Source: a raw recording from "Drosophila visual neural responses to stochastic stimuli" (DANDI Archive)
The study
The authors alter ion channel expression in single cell types of the fly motion-detection circuit and image direction-selective T4 (light-edge) and T5 (dark-edge) neurons, to ask how the timing of their inputs affects speed tuning. Mi1 is an excitatory input to T4.

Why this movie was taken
Going by its label (T4T5_GC6f_Mi1), it is a genetic control, Mi1 driver with no manipulation. A living female fly's optic lobe is imaged by two-photon microscopy (930 nm); T4 and T5 express GCaMP6f, brighter as calcium rises. Left: fluorescence, fixed contrast. Right: dF/F against each pixel's 25th percentile in this clip, from -98.5% (black) to +5204.6% (white). The clip covers 0 to 59.69 s in 195 frames, each averaging 4 raw frames (about 0.31 s at the stated 13 Hz; a header saying 3 Hz is taken as an error), so fast transients are blurred. Visual stimuli were used in the session, but what was shown here is not stored. Scale unknown. Motion correction leaves black margins and jumps (237 of 780 raw frames moved back); pixels that are black for part of the clip can give false, very large dF/F. Stripes or uniform flicker are probably stray stimulus light.

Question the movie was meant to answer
In this control fly, does T4/T5 fluorescence change during the session, and if so where and when, apart from motion and edge artefacts?

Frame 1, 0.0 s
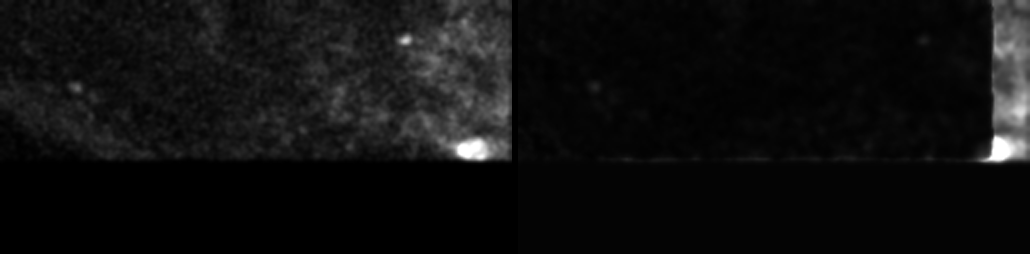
T4 and T5 neurons, the fly's first strongly direction-selective cells on the ON and OFF motion pathways, carry GCaMP6f here, so fluorescence reports calcium in their dendrites, axon terminals or cell bodies. From other work, T4 dendrites in the medulla compare excitation from Mi1 and Tm3 with differently timed inputs from neighbouring columns, T5 does the equivalent for dark edges in the lobula, and both send axons to the four direction-tuned layers of the lobula plate. The study shifts the timing of such inputs by altering ion channels. This fly, by its label, carries the Mi1 driver without that change, so it should show normal tuning.

At the start the labelled tissue looks mostly quiet. Diffuse, mottled signal, probably neuropil, fills one side of the field, with a fainter band at the opposite corner, a few small puncta and one intense spot that could be a bright terminal, a cell body or an indicator-rich fragment. Which layers these are cannot be told. Across most of the tissue dF/F is near zero, apart from weak values at two puncta. The huge dF/F in the strip and spot beside the margin ends at a straight edge, as expected where motion correction blanks pixels, so it is not evidence of calcium entry.

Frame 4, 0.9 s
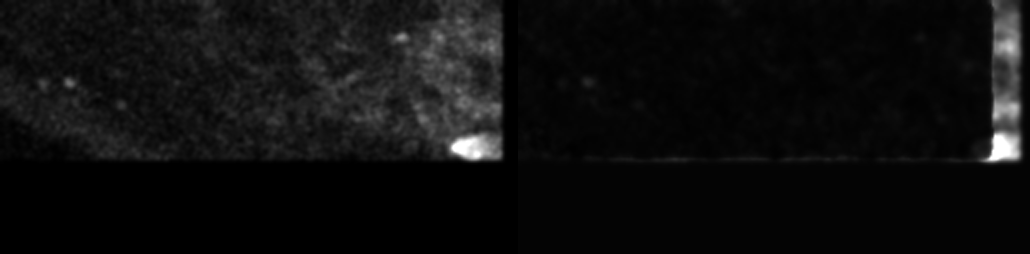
The T4/T5 neuropil stays near rest: its mottled fluorescence keeps about the same level across the interval, with no wave or patch of rising dF/F of the kind a moving edge might evoke in a group of neighbouring columns.

The only changes are in a few puncta. Beside the faint band, a second punctum becomes clear next to the first by 0.6 s and a third appears at 0.9 s, while the punctum at the edge of the mottled neuropil fades. These are probably thin neurites or boutons cut by the optical plane. Local calcium rises could brighten some, but the whole tissue shifts sideways over the same second, and a small accompanying change in depth would bring some processes into focus as others leave it. I favour movement, and brightening that persists with the tissue still would argue for calcium. The intense spot moves with the tissue and shows no clear response of its own.

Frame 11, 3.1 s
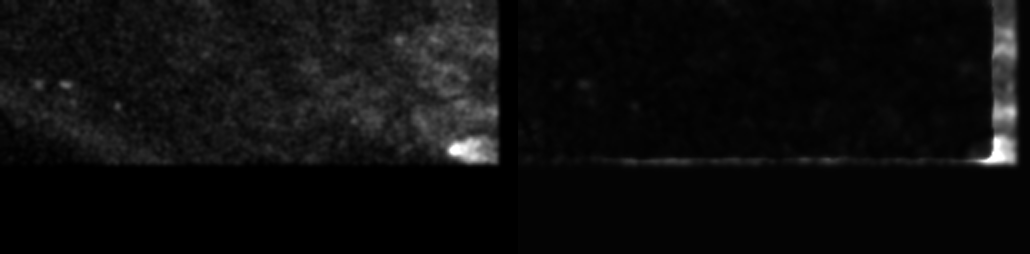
The T4/T5 neuropil stays at its resting calcium level for another two seconds. Its mottled texture keeps its brightness and dF/F stays near zero, so no group of columns shows a stimulus-driven response. Either no effective moving edge crossed their receptive fields, or any response was too small or too brief to survive the averaging.

The puncta beside the faint band, probably cut neurites or boutons, do not behave alike. The brightest persists throughout with weak dF/F, while its neighbour dims and is clearer again at 3.1 s. The third is lost after 0.9 s and returns by 3.1 s, when the tissue has shifted again slightly. That favours thin processes slipping in and out of focus, although small local calcium events remain possible. The punctum at the neuropil edge is still visible, though dimmer by 3.1 s, so its earlier fading was not a loss. The intense spot follows the tissue, and its dF/F changes only where it meets the blanked margin.

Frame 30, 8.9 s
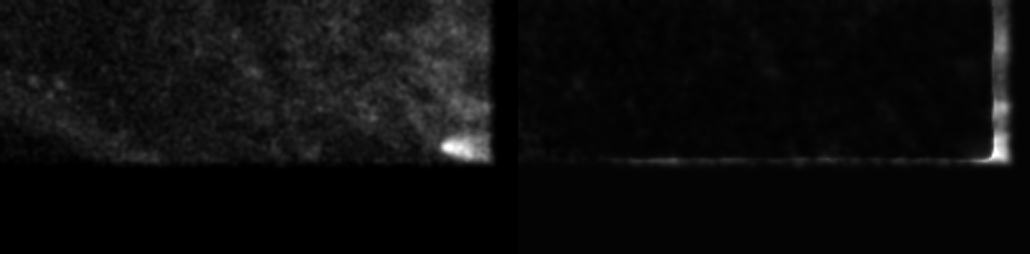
Most of the T4/T5 neuropil stays at rest, with two modest local changes. A patch of processes in the mottled neuropil, inward of the intense spot, is distinct by 4.0 s and stays through small back-and-forth shifts until about 8.0 s, then returns to its lowest level by 8.3 s. It gains only about a fifth to a third over its earlier brightness, so a few active columns are possible but a small change in focus would do as well. Without the stimulus record it cannot be tied to a moving edge.

The larger change is a second short streak deeper in the tissue, which roughly doubles over its resting level by 7.4 s and holds there through 8.9 s. A calcium rise in one or two neurites could do this. A slow change in depth is about as likely, since the punctum at the neuropil edge fades and the puncta beside the faint band dim over the same seconds, as obliquely running neurites entering and leaving the optical plane would. The intense spot loses signal slowly, and its dF/F changes with the shifting blanked edge.

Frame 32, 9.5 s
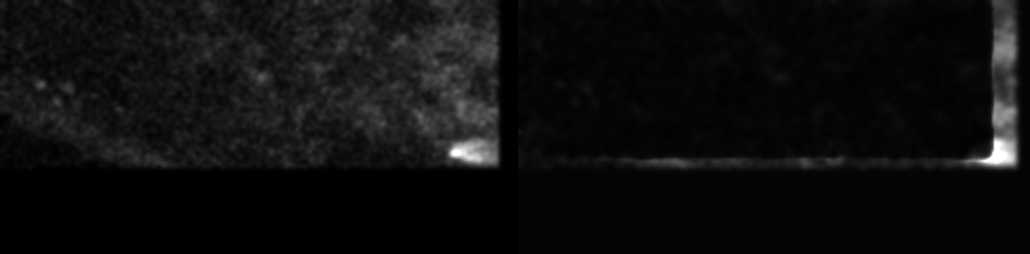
The T4/T5 neuropil remains at rest, with no patch or wave of rising calcium, and the processes that brightened inward of the intense spot do not recover. The short streak deeper in the tissue stays at about twice its resting level, slightly sharper and brighter at 9.2 s and dimmer and rounder by 9.5 s. It has now been raised for about two seconds, so it is not a single-frame flash as a process sliding through the plane would give. A sustained modest calcium rise in one neurite or bouton could hold it there, and so could a small lasting change in depth. The frame-to-frame flicker on top comes while the tissue slides sideways and is probably movement.

The puncta beside the faint band support some focus change. Two persist throughout, while a third between them weakens at 9.2 s and is visible again at 9.5 s. The larger dF/F around the intense spot appears as tissue moves into pixels usually blanked, so it does not show that this structure responded.

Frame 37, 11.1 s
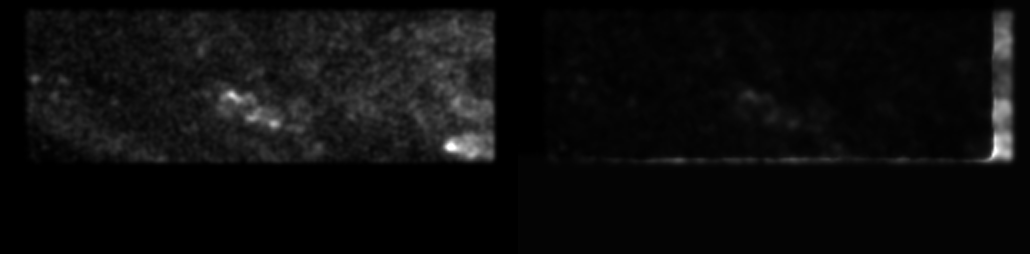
A chain of T4/T5 processes between the faint band and the mottled neuropil brightens sharply, the strongest candidate calcium response so far. The tissue is quiet until 10.5 s. A faint streak appears at the chain's end nearer the mottled neuropil at 10.8 s, and by 11.1 s several beads and small arcs along an oblique line are up to about five times brighter than at rest. Terminals or dendrites of a few neighbouring columns filling with calcium could produce this scalloped row, and GCaMP6f can rise this fast.

The last frame also gains new blank margins from motion correction, so a plane jump onto a bright layer remains possible. Against that, the tissue itself stays aligned with the previous frame almost exactly, and the intense spot, the faint band and the mottled neuropil barely change. Persistence or decay over the next frames should help decide.

On this very wide dF/F scale even dark grey can mean a several-fold rise. Against its own baseline, however, no patch away from the margins had more than about doubled before 10.8 s, and that was the short streak at 7.4 to 9.5 s. This response is therefore clearly larger.

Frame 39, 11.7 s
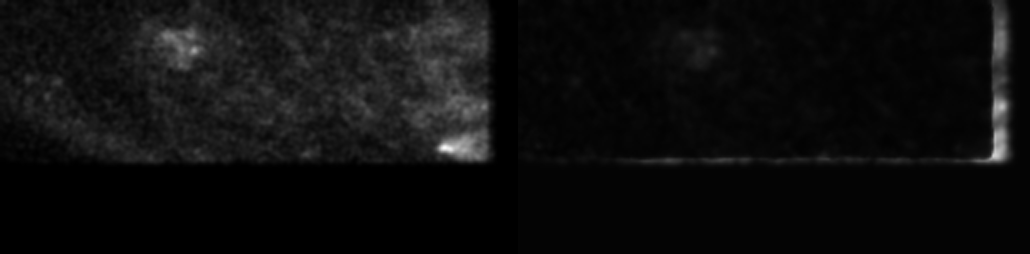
The T4/T5 response travels along its layer instead of staying in place, which strengthens the case for calcium. The activity began at 10.8 s at the chain's end nearer the mottled neuropil and filled the chain by 11.1 s. At 11.4 s the chain dims to a diffuse glow while a bead lights up beyond its far end, and by 11.7 s a compact cluster there is bright and the original chain is back near rest. The intense spot and the puncta beside the faint band shift together only slightly, much less than the activity advances, so sideways tissue movement cannot explain it.

Neighbouring columns keep their retinotopic order in these neuropils, so an edge crossing the fly's view would probably excite them in sequence, with fast decay behind it as GCaMP6f allows. A tilted layer sweeping through the optical plane remains possible, though less likely. The stimulus and the subtype, T4 or T5, remain unknown.

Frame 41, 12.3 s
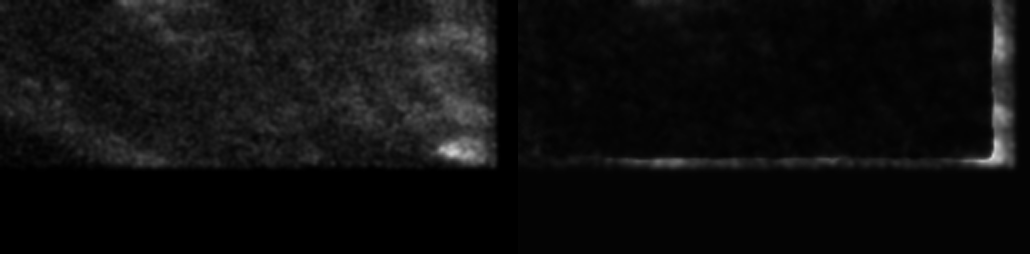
The T4/T5 activity keeps moving along its layer and reaches the edge of the field, which strengthens the case for columns being excited one after another. At 12.0 s the compact cluster stretches into an oblique, beaded row at about six times its resting brightness, with its brightest bead further from the mottled neuropil. By 12.3 s this row has faded to a residue, and the strongest remaining signal and dF/F lie at the field edge beyond it. In about 1.5 s the activity has crossed roughly a third of the field's width in one consistent direction, some thirty times farther than the tissue moved, and the tissue moved partly the opposite way.

A moving edge could produce such a sequence, each group losing calcium as the next is driven. The row loses about 70% of its rise within one averaged frame. That is somewhat quicker than the roughly 0.3 s half-decay implied for GCaMP6f in mouse dendrites (PMC5138832) but not far from it, so clearance explains it about as expected and a tilted layer crossing the optical plane, though not excluded, is not needed. The mottled neuropil shows no matching wave.

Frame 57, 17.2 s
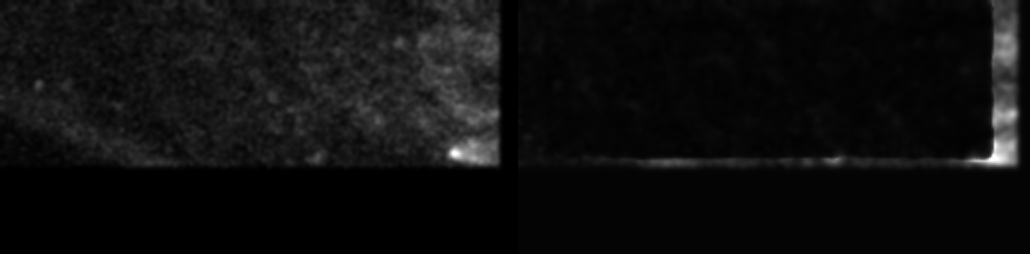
The T4/T5 neuropil returns to rest once the travelling activity has left the field. By 13.2 s the row and the signal at the field edge are gone, and no second wave follows through 17.2 s. If a moving edge drove the sequence, it has probably left the receptive fields in view, and calcium has been cleared from those processes.

One background change does not reverse. The diffuse level of the dark tissue is about a sixth higher from 12.6 to 17 s than at 4 to 10 s. Other control flies of this dataset show the same step at the same session time, and one of them (Tm3 driver) has its own travelling response at 10.8 to 12.3 s. Stray light from a screen that has become brighter explains the shared step best, so a light edge crossing the view, read out by T4, is the likeliest cause of the sequence, although the stimulus is not recorded.

The tissue jumps again by 14.8 s, exposing new margins, and blurs at 16.3 s, yet the row does not reappear, so sideways motion alone does not recreate it. The puncta beside the faint band and the intense spot sharpen as the activity disappears, so a small depth change may have contributed. The strong dF/F around the intense spot still follows the blanked margin.

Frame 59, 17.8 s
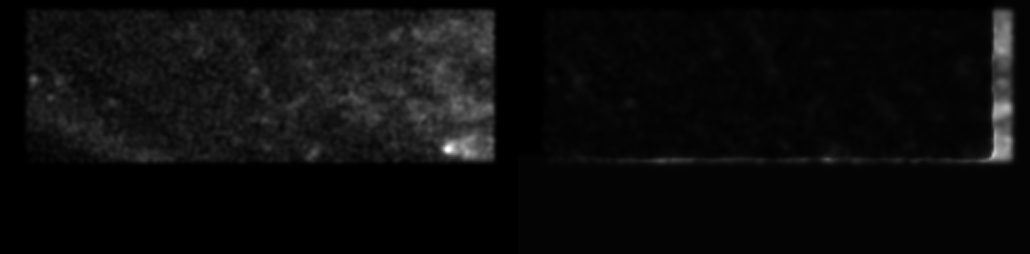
The T4/T5 neuropil stays at rest, with no sign of the row of processes that lit up in sequence from 10.8 to 12.3 s. The tissue is displaced again, exposing new blank margins by 17.8 s, yet nothing brightens along that layer. This second displacement without a bright row again argues weakly against sideways motion as its cause, but does not test a change in depth. On this wide dF/F scale a modest response could still go unseen.

The puncta beside the faint band, probably cut neurites or boutons, change only slightly. The brightest persists, while its neighbour and a third, weaker punctum become a little clearer by 17.8 s as the tissue moves, which fits small focus shifts better than separate calcium events. The intense spot keeps its brightness and moves with the tissue. The dF/F beside it weakens only where the blanked margin changes, so it does not report calcium being cleared.

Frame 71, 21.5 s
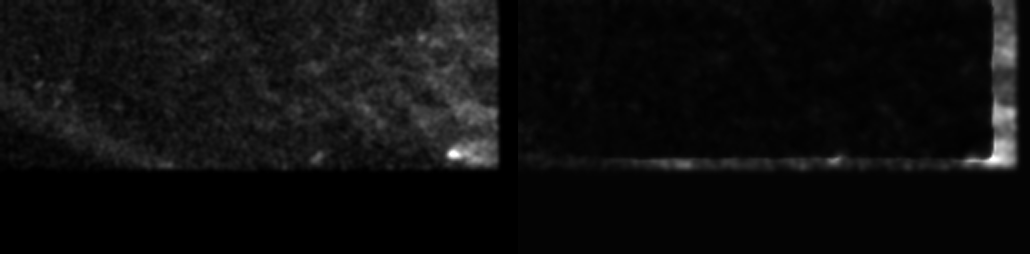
The T4/T5 neuropil stays at rest for nearly four more seconds. No row of processes lights up in sequence as it did from 10.8 to 12.3 s, and the mottled neuropil shows only small fluctuations with no consistent direction. About nine seconds have now passed without a second wave, while the diffuse background stays at its raised level, as a steadily bright screen would give. T4 and T5 respond to moving edges and not to constant light, so quiet tissue under an unchanging screen is what their tuning predicts.

The small puncta, probably cut neurites or boutons, fluctuate separately. The neuropil-edge punctum followed from here lies between the faint band and the intense spot and is not the one seen at the neuropil edge in the first seconds, which has faded from the plane. It blurs by 19.1 s, sharpens at 19.7 s, weakens at 20.3 s and is clear again by 20.9 s. The puncta beside the faint band are clearest near 19.1 s and much dimmer by 21.5 s, when the tissue jumps again. Small depth shifts explain this best, though weak local calcium changes remain possible. The intense spot persists, and the stronger dF/F near it at 21.5 s follows tissue moving into usually blanked pixels.

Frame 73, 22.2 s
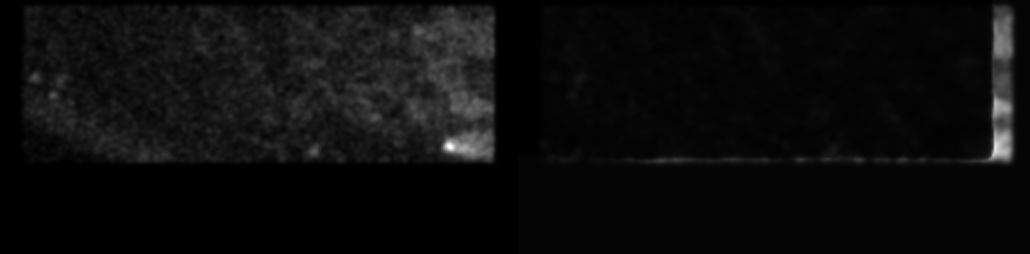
The T4/T5 neuropil stays at rest while the brain moves, with no row of processes lighting up along the layer that was active from 10.8 to 12.3 s. At 21.8 s the mottled neuropil, the faint band and the intense spot all blur together, as expected when raw frames from different positions are averaged. The spot's broader, softer outline there is therefore smearing, not calcium spreading into neighbouring processes, and it is compact again by 22.2 s.

The three puncta beside the faint band, dim at 21.5 s and lost in the blur, are distinct again by 22.2 s, and the one at the neuropil edge also returns. Because they recover together as the image sharpens, movement and refocusing explain them better than separate calcium events. This further large displacement, again without a bright row, argues a little more against sideways motion as the cause of the earlier sequence, but still does not exclude a change in depth.

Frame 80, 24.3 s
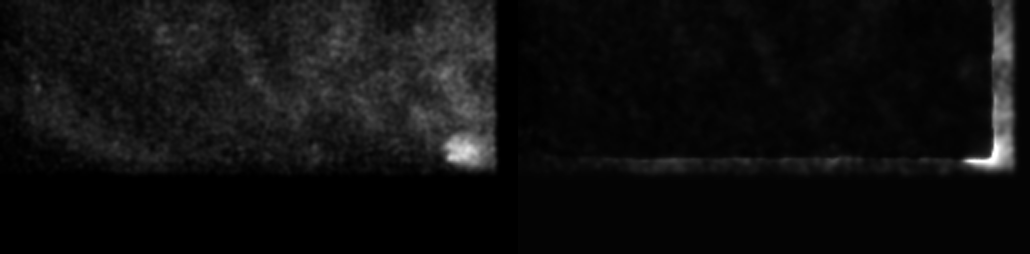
T4/T5 processes become active again, and the signal shifts across the neuropil over about 1.2 s. It begins at 22.8 s with beads near the neuropil-edge punctum, about three times brighter than at rest, and a clearer lobed profile near the intense spot. At 23.1 s a bead at the starting end of the earlier chain reaches about 3.5 times rest, by 23.4 s a beaded network deeper in and a long thin neurite join, and by 24.0 s the brightest clusters lie farther along while the first beads are back at rest. One of these late clusters lies where the compact cluster shone at 11.7 s. The edge punctum and those beside the faint band stay nearly fixed and visible until 24.0 s, so calcium explains this better than sideways motion or a large focus shift.

This sequence runs broadly the same way as the first and revisits some of its sites, and adds a second branch in the mottled neuropil. A repeated movement across the fly's view could drive both. Another control fly (Tm3 driver) also responds between 22.8 and 24.3 s of its session, which favours the visual stimulus over spontaneous activity.

The intense spot and its attached profile nearly double in total signal from 23.4 to 24.0 s without moving, their first plausible separable response. At 24.3 s the tissue jumps and blurs.

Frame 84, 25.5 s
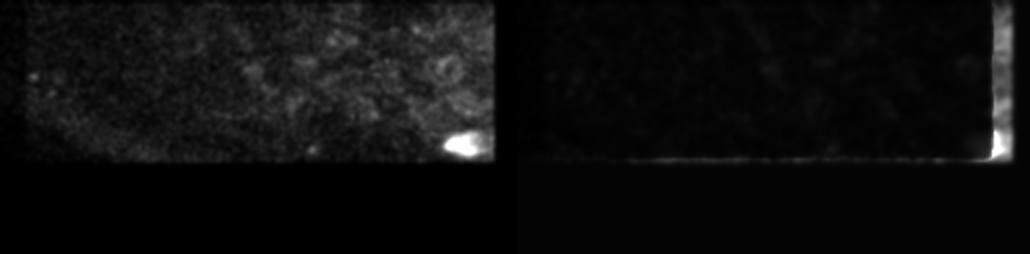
The T4/T5 processes that lit first in the second sequence are back at rest, but those that lit last stay raised. Once the tissue refocuses at 25.5 s, the beads near the neuropil-edge punctum have returned to baseline, while the clusters farthest along are still at about twice theirs, down from roughly three times at 24.0 s. A short chain deeper in the neuropil has also been near twice its resting level since 24.3 s, through blur and recovery alike. Calcium cleared slowly from these processes, or a continuing weak drive, could hold them up. A lasting change in depth could do so too, since a small ring above the intense spot, first faintly visible at 23.7 s, is clear at 25.5 s. The ring could be a looping neurite or a cell body with an indicator-poor nucleus.

The intense spot turns from a broad, dim, lobed profile into a compact, much brighter one as the tissue sharpens, so refocusing accounts for most of that change. Its total signal had already nearly doubled by 24.0 s, before the blur, and gains only a little more here, so a slow calcium rise begun in the sequence remains about as likely as a depth shift.

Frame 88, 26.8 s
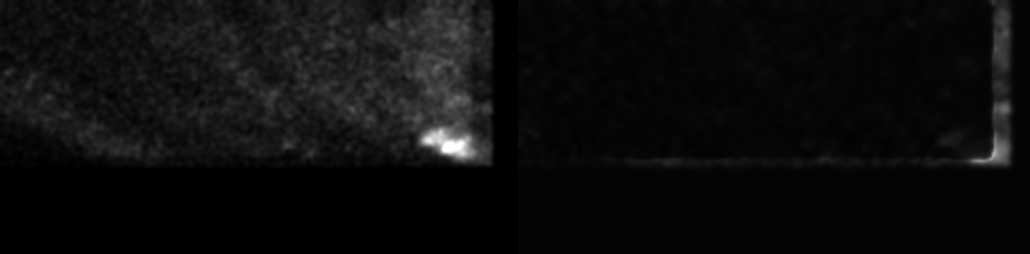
The remaining T4/T5 activity dies away. A short oblique chain deeper in the mottled neuropil, at about twice its resting level since 24.3 s, is at its clearest at 25.8 s and then falls steadily to about 1.8 times rest by 26.5 s, when mainly its first bead is left. The far clusters of the second sequence fall over the same time from about 1.9 to 1.3 times rest. The punctum at the neuropil edge and those beside the faint band barely move until 26.2 s, so this looks like the tail of the sequence and not a new response. Nothing advances along the layer. The ring near the intense spot is also still raised, so a depth change that is slowly relaxing fits about as well.

The intense spot stays bright and compact through 26.5 s, at about twice the total signal it had before the sequence. At 26.8 s it splits into two lobes and the edge punctum appears faintly doubled with a similar offset. This is probably averaging of two brain positions, not a new process filling with calcium, and the beads' disappearance in that blurred frame cannot be read as clearance.

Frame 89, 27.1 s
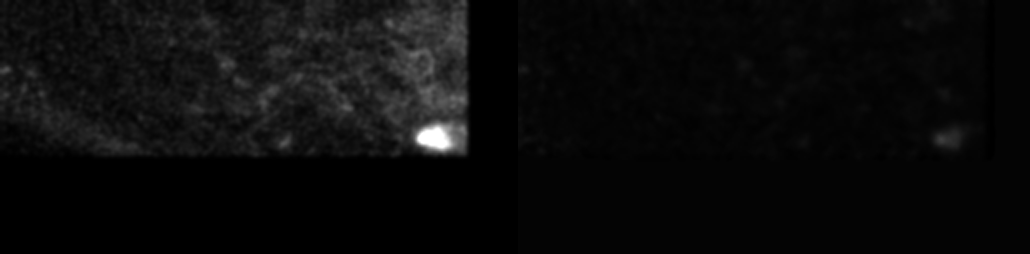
The T4/T5 neuropil stays near rest as the brain settles in a displaced position, and no new sequence of active processes appears. The intense spot's two lobes merge back into one compact, bright profile by 27.1 s, which supports the view that averaging two brain positions split it and that no second process had filled with calcium. Its total signal is now about twice its level before the second sequence. Its weak dF/F partly reflects a bright structure lying over pixels it does not usually occupy, but a slow calcium rise cannot be excluded.

The ring near the spot, the punctum at the neuropil edge and faint, thread-like neurites in the mottled neuropil all become clear together, as refocusing would produce. One or two beads of the short chain are also visible again, so their complete loss in the blur was not clearance. They are at only about 1.4 times rest, however, down from about 2.2 at 25.8 s, so the chain has truly faded. That fits calcium being cleared over a second or so, or the slow end of a focus change.

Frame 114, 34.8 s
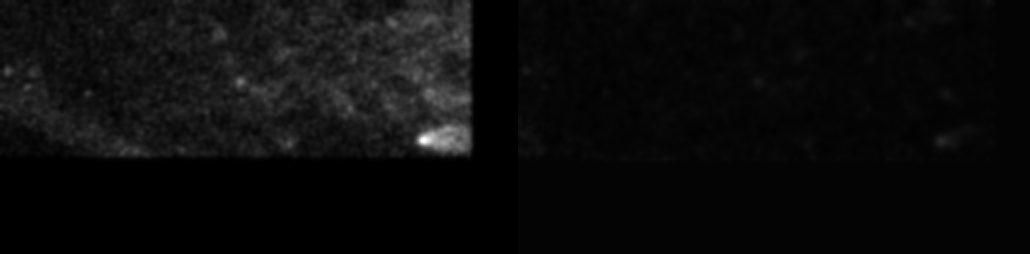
The brightest T4/T5 structure loses nearly half its signal over several seconds, while the surrounding neuropil stays near rest. The intense spot, broad and saturated at 27.1 s, shrinks toward its tip by 29.5 s, then changes more slowly, leaving a small bright point joined to a dimmer, mottled profile. The tip hardly moves, so sideways motion cannot explain the loss. The nearby ring fades over the first two seconds, so a drift in depth is likely. A slow calcium decline is also possible, as in a cell body or thick process, where calcium clears more slowly than in fine terminals.

No advancing row appears between 27.4 and 34.5 s. The diffuse background, which had fallen by about a sixth since 24 s, stays low until about 32 s, as a darkened screen would give, and then climbs again. At 34.8 s, on that climb, one bead between the faint band and the mottled neuropil reaches about 2.3 times rest within one frame, with a fainter spot further back toward the field edge where the first sequence left. Its neighbours stay in register, so this is probably the start of a third calcium response. Another control fly (Tm3 driver) is responding at this session time.

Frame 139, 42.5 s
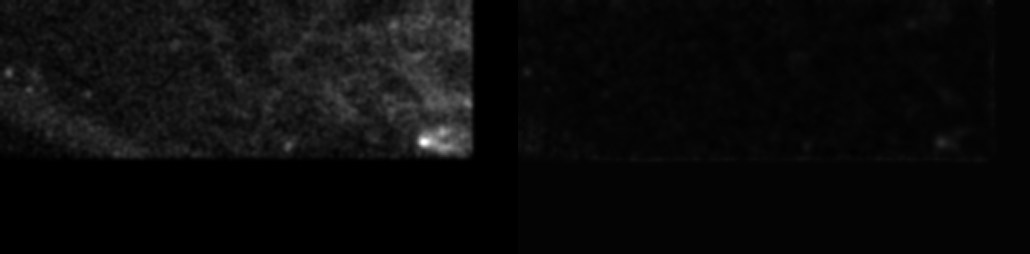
A third T4/T5 sequence runs briefly, and this time toward the mottled neuropil. The bead that brightened at 34.8 s is joined at 35.1 s by an oblique, beaded row extending from it toward the neuropil-edge punctum, at about 2.4 times rest. By 35.4 s only a trace remains at the row's far end, and by 35.7 s it is gone. The puncta beside the faint band stay bright and in place, so calcium explains this better than movement. The advance is roughly opposite to that of the first sequence, and the processes that dominated then stay near rest. Other T4/T5 subtypes, tuned to the opposite direction, are the likeliest reason, if the edge now moves the other way. The response again falls as the background light rises, as a light edge crossing the view would give.

No further activity follows through 42.5 s, while the background holds its raised level. The bright structure settles after a further small loss. Its point stays intense, even through the sideways jump at 40.0 s, while the attached profile dims slightly and by 42.5 s is brighter at its rim than in its middle. A bundle of terminals or a cell body with an indicator-poor nucleus could look like this. The plateau fits a depth drift that has stopped or calcium back at baseline.

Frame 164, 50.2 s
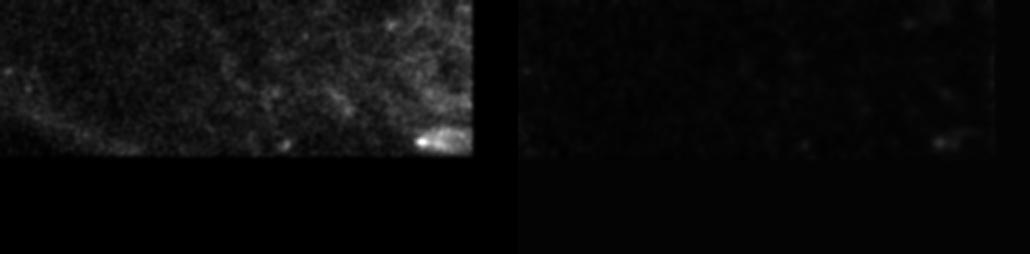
A fourth T4/T5 sequence crosses the field from 46.2 to 47.7 s, toward the mottled neuropil. It begins at the field edge where the first sequence left, with a cluster at about twice rest by 46.5 s, continues at 47.1 s as an oblique row at 3.5 times rest, and ends at 47.4 s in a compact cluster at 3.6 times rest. In about a second it covers nearly a quarter of the field's width, far more than the tissue moves. This is the reverse of the first sequence, and its last sites include those of the brief response at 35.1 s. The faint band also doubles in brightness at 46.5 to 46.8 s, before the tissue is displaced, so processes there probably respond as well.

The displacement and softening from 47.1 s mean a depth change contributes to later details, such as a thin curved neurite at 47.4 to 47.7 s and a cluster lingering weakly to 48.6 s. The background light falls by about a sixth just after, so a dark edge, read out by T5, is the likely drive. Another control fly (Tm3 driver) responds at the same session time.

The bright structure gains about half again in signal by 48.6 s, mostly in its profile, which now shows streaks spreading from the point like a bundle of neurites. As after 24.0 s, slow calcium and a focus shift both remain possible.

